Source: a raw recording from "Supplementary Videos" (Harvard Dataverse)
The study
The authors place multicellular spheroids in 3D matrices that are either elastic or viscoelastic (stress-relaxing) and compare how the tissue behaves over time. The other videos in the archive are computer simulations and do not apply here. The archive names neither cells nor material; human MCF10A breast epithelial cells in alginate hydrogel are inferred from recall of the paper, not verified.

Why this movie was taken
It is one of two example recordings shown side by side, one spheroid per matrix type. This file is the elastic matrix, treated here as the reference condition. Greyscale transmitted light (inferred from appearance), one plane, no fluorescent marker recorded; features outside the spheroid are not identified. 123 frames, 20 min apart, 0 to 40 h 40 min (hours:minutes inferred from the source timestamps). Time since embedding, matrix stiffness and pixel size are unknown; no stimulus is recorded. The video is compressed and cropped at top and bottom to remove the timestamp and scale bar. Whole-field brightness flicker, strongest at frames 24, 39, 58 and 103 (counting from 1), is an imaging artefact. A single plane limits what can be seen of depth or volume.

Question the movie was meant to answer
What, if anything, happens to the size, outline and surroundings of a spheroid in an elastic matrix over about 40 h?

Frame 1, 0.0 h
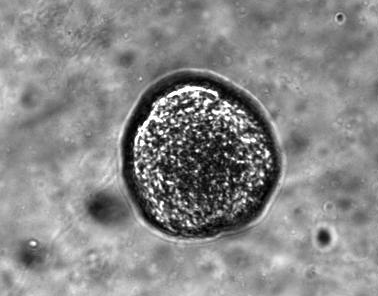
The system is a ball of many cells, probably MCF10A breast epithelial cells, enclosed in a matrix that is probably alginate. In epithelial spheroids generally, cadherin junctions hold neighbours together and actomyosin tension rounds the surface, while division adds volume that has to push the surroundings aside. An elastic matrix stores that push and keeps pressing back, whereas a stress-relaxing one yields as its bonds rearrange. Mammalian cells cannot enzymatically digest alginate, so if this is the material, the tissue can make room only by deforming or breaking it. The recording asks whether the spheroid grows, changes shape or sends cells out under that lasting confinement.

At the start the tissue is compact and cohesive. Its outline is nearly round and smooth, with a shallow notch on its lower margin and no protrusions or escaping cells in this plane. Individual cells cannot be resolved in the densely granular interior, and the darker middle fits a longer light path through thick tissue, so it is not evidence of a dead core. The dark rim is probably largely refraction at the curved edge, not a separate cell layer. Faint streaks in the nearby matrix could be strain or gel texture; one frame cannot show whether the spheroid is already pressing on it.

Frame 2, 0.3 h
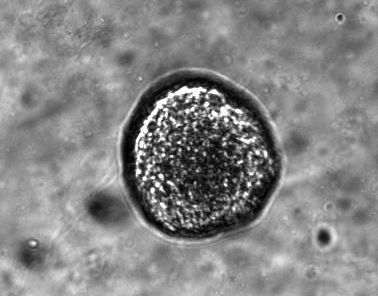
The cells are rearranging their contents, and perhaps their positions, inside a boundary that holds still. Within 20 minutes more than half of the bright grains have changed place, leaving roughly two in five where they were, and the bright arc beneath the upper margin has broken into shorter segments. The outline, its lower notch and the streaks and particles in the matrix stay essentially where they were, which makes a change of focus or a drifting sample an unlikely main cause.

This turnover suggests living, active tissue. Organelle transport and small cortical shape changes could reshuffle light-scattering granules this quickly, and cells sliding past one another may add to it, but unresolved cell borders and the 20-minute gap prevent separating these. No net growth or outward push on the matrix is detectable yet, as expected over a time far shorter than a typical mammalian cell cycle.

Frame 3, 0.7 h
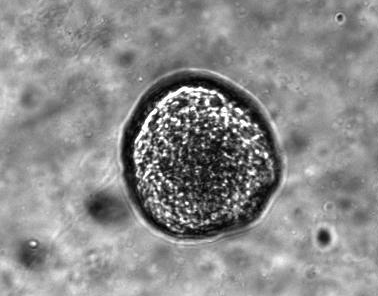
The tissue keeps turning over internally while its boundary holds, so the activity of the first 20 minutes was not a single event. About half of the bright grains have again changed place, and the darker middle persists. The bright arc beneath the upper margin is more continuous again, so its earlier break-up was a fluctuation and not a lasting change in the surface cells. Small dark, rounded patches edged by bright grains lie just beneath that margin. They could be cell bodies or vacuoles, but this contrast cannot identify them.

Ongoing organelle movement and actomyosin-driven shape changes, perhaps with cells shifting past neighbours, probably sustain the reshuffling. These forces apparently balance within the tissue or are too small to move the matrix visibly: the outline is unchanged apart from a barely detectable kink on its left flank, and nearby streaks and particles stay in place. There is still no measurable growth and no cell leaving.

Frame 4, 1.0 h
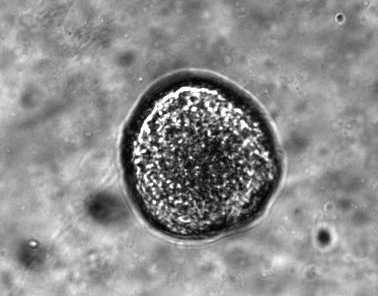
The spheroid remains in the same state, internally busy but mechanically quiet at its edge. Its granules have been reshuffled again across most of the tissue, and the dark patches beneath the upper margin cannot be matched to those of 20 minutes ago. A small dark spot ringed by bright material now sits there, but it can't be traced back. Such short-lived features fit organelles or vacuoles moving through the plane, or cells shifting slightly, better than fixed structures, though none can be identified here.

The faint kink on the left flank has largely smoothed out, so it was probably a passing fluctuation of the surface cells, not the start of a protrusion. The lower notch persists, and the nearby matrix streaks and particles have not visibly moved. One hour of activity has therefore produced no detectable expansion, escape of cells or new matrix deformation in this plane. That does not yet show that the matrix is restraining growth, because little growth is expected so soon.

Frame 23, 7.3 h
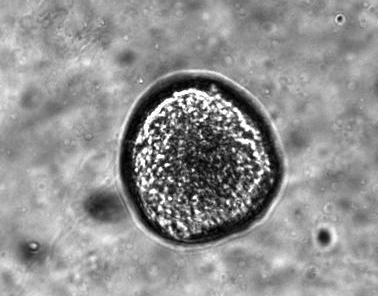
The spheroid has begun to enlarge unevenly while staying cohesive. Its diameter has grown by roughly 2% since 1.0 h. Measured against the matrix, the lower margin has advanced by about 2% of the diameter and the left and right flanks by about 1% or less, while the top has barely moved. The advance persists over the last hour, so it exceeds the frame-to-frame flicker. The lower notch has opened into a broad, flattened to slightly concave stretch on the lower right flank.

Cell growth and perhaps some divisions could supply the added area over these hours, but no division is resolvable, and cells shifting toward that side or into this plane would look similar. The uneven advance probably reflects locally weaker resistance or stronger cell pushing there. The matrix shows no clear local answer yet: most particles, near and far, have moved together by about 1% of the spheroid's diameter, which is sample drift, and the dark body beside the lower left flank is not clearly displaced outward.

A loose round body passed through the field between 1.3 and 2.0 h without touching the tissue, so free cells or debris do drift past. Granules keep reshuffling, and no cells have escaped from the spheroid.

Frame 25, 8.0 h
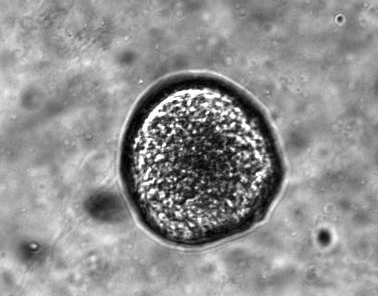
The surface cells on the right side are reshaping the boundary without enlarging the spheroid. By 8.0 h that flank has turned from a smooth curve into flatter stretches meeting at blunt corners: a slight shoulder on the upper right, a more pointed tip at mid-flank and a sharper bump on the lower right. Most of this appeared in the last 20 minutes, while the upper, left and lowest margins kept their positions, so the earlier downward advance has held but not continued measurably.

Small groups of cells probably bulge at the corners while cortical actomyosin tension flattens the stretches between them. Uneven matrix resistance could add to this, and a slight focus shift could exaggerate the corners. Earlier kinks smoothed out, so these may also be passing.

Granules are largely reshuffled again, although a bright band inside the right flank remains roughly recognizable, so some arrangements outlast 20 minutes. Nearby matrix features have not visibly moved, and no cell has left.

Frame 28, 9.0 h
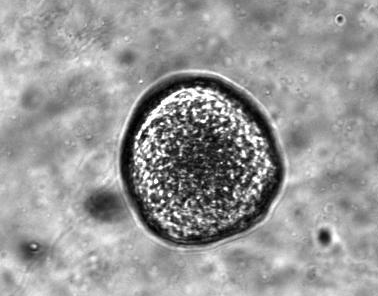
The surface cells on the right side are relaxing most of the corners they had just formed, so the reshaping was largely a reversible fluctuation and not the start of invasion. The upper-right shoulder has smoothed away, the mid-flank tip has become blunter, and the lower-right bump has softened progressively over the hour, leaving only a slight corner. The spheroid's overall width and height are unchanged within what can be measured, so the tissue redistributed its edge without detectable growth.

Cortical actomyosin tension and cell–cell adhesion probably pull small bulges back in, helped by the elastic recoil of a matrix that stores the push. A small focus shift could account for part of the softening, although neighbouring particles look equally sharp.

Inside, granules keep reshuffling, while the bright arc beneath the upper-left margin has become thicker and more continuous, as it has before. The nearby matrix has not visibly moved and no cells have escaped.

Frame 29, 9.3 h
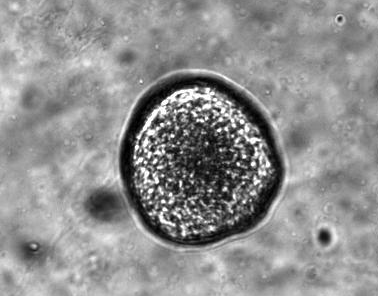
The surface cells on the lower right are still smoothing that flank, while the spheroid as a whole holds its size. The last slight corner there has rounded into a continuous curve. The shallow dip near the bottom of the spheroid, in the same place as the notch seen at the start, has deepened slightly between this curve and the lowest margin. The blunt mid-flank tip persists, so relaxation is uneven: one bulge has been absorbed while another has lasted more than an hour.

Cortical tension and adhesion probably spread the bulging cells along the surface. Because the dip keeps its place, it more likely marks a lasting restraint, such as a stiffer patch of matrix or a contractile group of cells, than a chance meeting of two bulges. The dark rim looks thicker along this flank, which more likely reflects a changed surface slope or slight refocus than a new cell layer.

Granules have again been reshuffled through most of the tissue, yet the bright arc beneath the upper-left margin remains recognizable. Any change in overall width or height is within frame-to-frame variation, nearby matrix features stay in place, and no cell has escaped.

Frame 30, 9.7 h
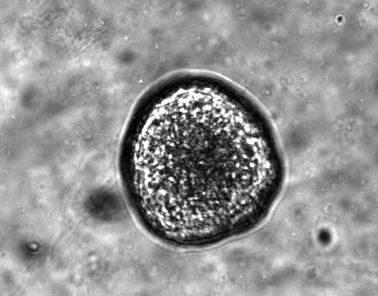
The spheroid is in a quiet phase at its edge, with the surface cells holding the shape they had reached while the tissue inside keeps rearranging. Overall width and height are unchanged within frame-to-frame variation. The blunt mid-flank tip and the shallow indentation near the bottom both persist, so cortical tension has not absorbed every irregularity. The lower-right flank looks slightly flatter, but this is too small to count as renewed reshaping.

Inside, most granules are reshuffled again, and the bright arc beneath the upper-left margin has become patchier. Beneath the right flank, a dark oval patch and the bright band beside it remain recognizable, suggesting that a cell or group of cells there stayed roughly in place while smaller contents moved. The darker middle looks somewhat broader, probably because light-scattering organelles shifted or focus changed slightly; it is not evidence of cell death.

The nearby matrix is still and no cell has escaped.

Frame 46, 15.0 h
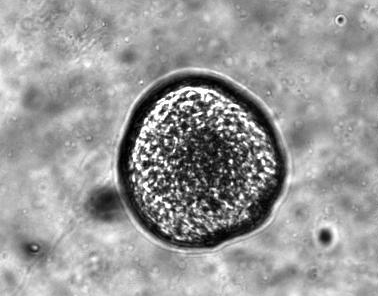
The spheroid is slowly enlarging while its lower-right surface folds into lobes. Since 9.7 h it has widened by roughly 2–3%, with both flanks moving outward against the matrix, and lengthened by 1–2%. The diameter is now rising by about 0.4% per hour, more than twice the pace of the first five hours. The extra width is already present by 14.0 h and holds for the last hour, so it is not flicker. Cell growth and division probably contribute, although cells flattening or shifting into this plane could look similar.

The mid-flank tip has broadened into a rounded bulge. A small notch now separates it from a lower-right lobe, and the indentation near the bottom has sharpened. Cells probably push unevenly there, while cortical tension or stiffer matrix holds the notches back.

The spheroid's edge now overlaps more of the dark body at lower left, which has not moved outward, so that body probably lies partly out of plane. Nearby streaks are clearer, from strain or focus. Granules keep reshuffling, and no cell has escaped.

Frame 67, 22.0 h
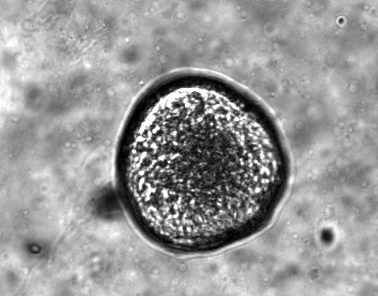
The tissue is still enlarging slowly as one cohesive mass, and the cells along its lower side have filled in the sharpest fold. Since 15.0 h the spheroid has grown by about 3% in both width and length. Measured against the matrix, the lower and left margins advance most, each by about 2–3% of the diameter, while the top and upper right gain less than 1%. This was largely present at 21.0 h and persists.

Cell growth and division could supply this area, though neither is resolvable. If the whole ball grew evenly, this would be roughly 9% in volume over seven hours, probably slow for dividing epithelium. That fits elastic resistance but does not prove it.

The indentation near the bottom has opened into a long, nearly straight flank ending at a blunt lower-right corner, and the notch above that corner is shallower, so the lobes did not become invading buds. Cortical tension probably spans the former fold while cells keep pushing at the corner.

The nearby streaks are fainter, making refocus likelier than lasting strain. Granules keep reshuffling, and no cell has escaped.

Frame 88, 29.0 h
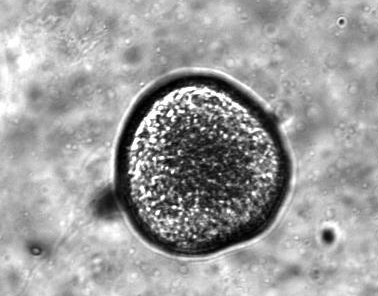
The spheroid goes on expanding as one cohesive mass, at a somewhat slower pace. Since 22.0 h its width, height and mean diameter have each grown by about 2%, or about 0.3% per hour against 0.4% per hour before. Rising elastic resistance, fewer divisions or simply normal variation could explain the difference. In agarose gels, solid stress that builds up around a growing spheroid suppresses division (PMC2645686), but no such stress is measured here.

A small dark bump interrupts the smooth edge on the upper right flank, with bright material and a faint round body about an eighth of the spheroid's width beside it. It was absent 20 minutes earlier. A bleb or an extruding cell could look like this, but a loose cell or debris passing over the edge is likelier, because such bodies have crossed the field before. Invasion is not shown.

Elsewhere, the tissue has rounded its lower-right corner into a broad lobe and smoothed the notch above it, and the dip near the bottom has deepened again. The matrix now answers faintly: relative to distant particles, those closest to the tissue have all shifted outward since the start, by just under 1% of the diameter.

Granules keep reshuffling, although some rows on the left survived 20 minutes. The darker middle is broader, perhaps from thicker tissue or refocus.

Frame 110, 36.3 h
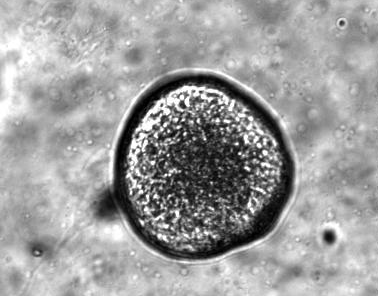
The tissue is still expanding as one cohesive mass, and the bump on the upper right flank was not an invasion. It was gone within 20 minutes, leaving a smooth edge with no track. At that moment a loose round body, about an eighth of the spheroid's width, lay free beyond the top of the tissue, and 20 minutes later it too had disappeared. A free cell or debris drifting past therefore explains the bump better than a retracted protrusion.

Since 29.0 h the spheroid has widened by about 2% and lengthened by 1–2%, advancing on all sides, and the larger width holds over the last hour. Its pace, about 0.3% in diameter per hour, is the same as in the previous seven hours, so expansion continues steadily and has not stalled. Growth and division probably supply the area, although flattening could too.

The lower-right lobe and the dip beside it persist, so the cells there probably keep a stable balance between pushing and restraint. A bright cluster inside this flank outlasts 20 minutes while many granules reshuffle. Relative to distant particles, those closest to the tissue have all moved outward since the start, by about 1% of the diameter, so the growing tissue probably displaces the matrix next to it.

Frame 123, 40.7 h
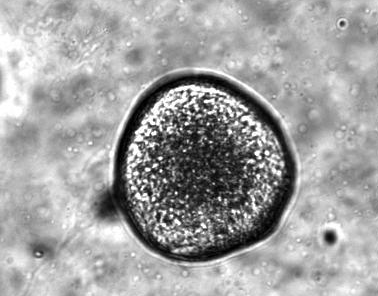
The spheroid ends the recording as a cohesive, rounded tissue that is still expanding. Since 36.3 h its width, height and mean diameter have each gained about 1%, which is about 0.3% per hour, the same pace as in the previous hours, so its outward push has not died away. The dip beside the lower-right lobe has become slightly shallower, leaving a nearly straight flank that meets a blunt corner. This shape was already there at 39.7 h and holds for the last hour. Cells probably filled part of the dip while cortical tension spanned it, much as at 22.0 h.

A bright streak just inside the lowest margin also lasts that hour, so some surface cells there may be staying in place while granules elsewhere keep reshuffling. Particles closest to the tissue have moved outward relative to distant ones by about 1.4% of the diameter since the start, small beside the edge's own advance but all in the same direction. No escaped cell is visible.

Over 40 h the tissue has grown by about 14% in diameter and 30% in projected area without sustained budding or invasion in this plane. If it grew evenly in depth, its volume rose by nearly half. Elastic confinement could explain this slow, rounded growth, but so could slow proliferation; this recording alone cannot decide.

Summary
The spheroid behaves as one cohesive epithelial-like tissue that slowly enlarges inside a confining matrix while its contents keep rearranging. Adhesion and cortical actomyosin tension probably hold its edge together. Growth and division could supply the added area, but neither is resolved.

During the first hour about half of the bright granules changed place every 20 minutes inside an essentially fixed outline. Mean diameter then rose throughout: by about 0.2% per hour in the first 5 h, 0.4% per hour until 22 h, and about 0.3% per hour to the end. Growth therefore slowed modestly but never stopped.

Corners sharpened on the right flank at 8.0 h and mostly relaxed by 9.3 h. Lobes on the lower right then formed and softened beside a dip that lasted the whole recording. A bump at 29.0 h was present for one frame only. Twenty minutes later a loose round body lay free beyond the top of the tissue, so the bump was probably a passing cell or debris.

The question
For size and outline the answer is clear: the spheroid enlarges by about 14% in diameter and 30% in projected area (nearly 50% in volume if it grew evenly), and stays rounded without sustained buds or visible escaping cells (0.0, 22.0 and 40.7 h).

For the surroundings the answer is partial. The whole field drifts by about 5% of the spheroid's diameter. Once this is removed, the particles closest to the tissue have all moved outward by 40.7 h, by about 1.4% of the diameter on average, and the shift fades with distance. The tissue therefore probably pushes the matrix aside. The shift is about a fifth of the edge's own advance, perhaps because many of these particles lie out of plane or because the gel is compressed. In agarose, growing spheroids compress the gel mainly close to their surface (PMC2645686).

In the paired viscoelastic recording the spheroid already bears pointed protrusions at the start and extends long multicellular strands by 40 h, so invasion would have been recognizable here. With one spheroid per matrix and unlike starting shapes, the pair is consistent with elasticity keeping growth rounded but cannot prove it.

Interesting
The tissue advances on every side but unevenly. After drift is removed, the lower and lower-left margins gain about 9% of the diameter, the top and upper right about 5%. Local matrix weakness or uneven proliferation could explain this; in agarose, cell division is reduced on the sides under higher stress (PMC2645686). I am moderately sure of the asymmetry, but not its cause. Embedded beads and a division marker, imaged in 3D, would test both.

The lower-right flank holds a shallow dip, about 2% of the diameter deep, at the same place from the first frame to the last, while the corner beside it sharpens and softens. A stiff matrix patch or a persistent contractile group of cells could hold it back. I am fairly sure it persists. Local stiffness mapping, a myosin reporter and brief myosin inhibition would separate these explanations.

Compact bright bodies around the spheroid stay roughly constant in number for about 30 h, then look more numerous in the last 8 h. They could be shed vesicles, cell debris or mineral precipitate, but a focus change could also reveal existing particles. My confidence is low. A membrane dye, a death marker, z-stacks and a cell-free gel control would distinguish them.

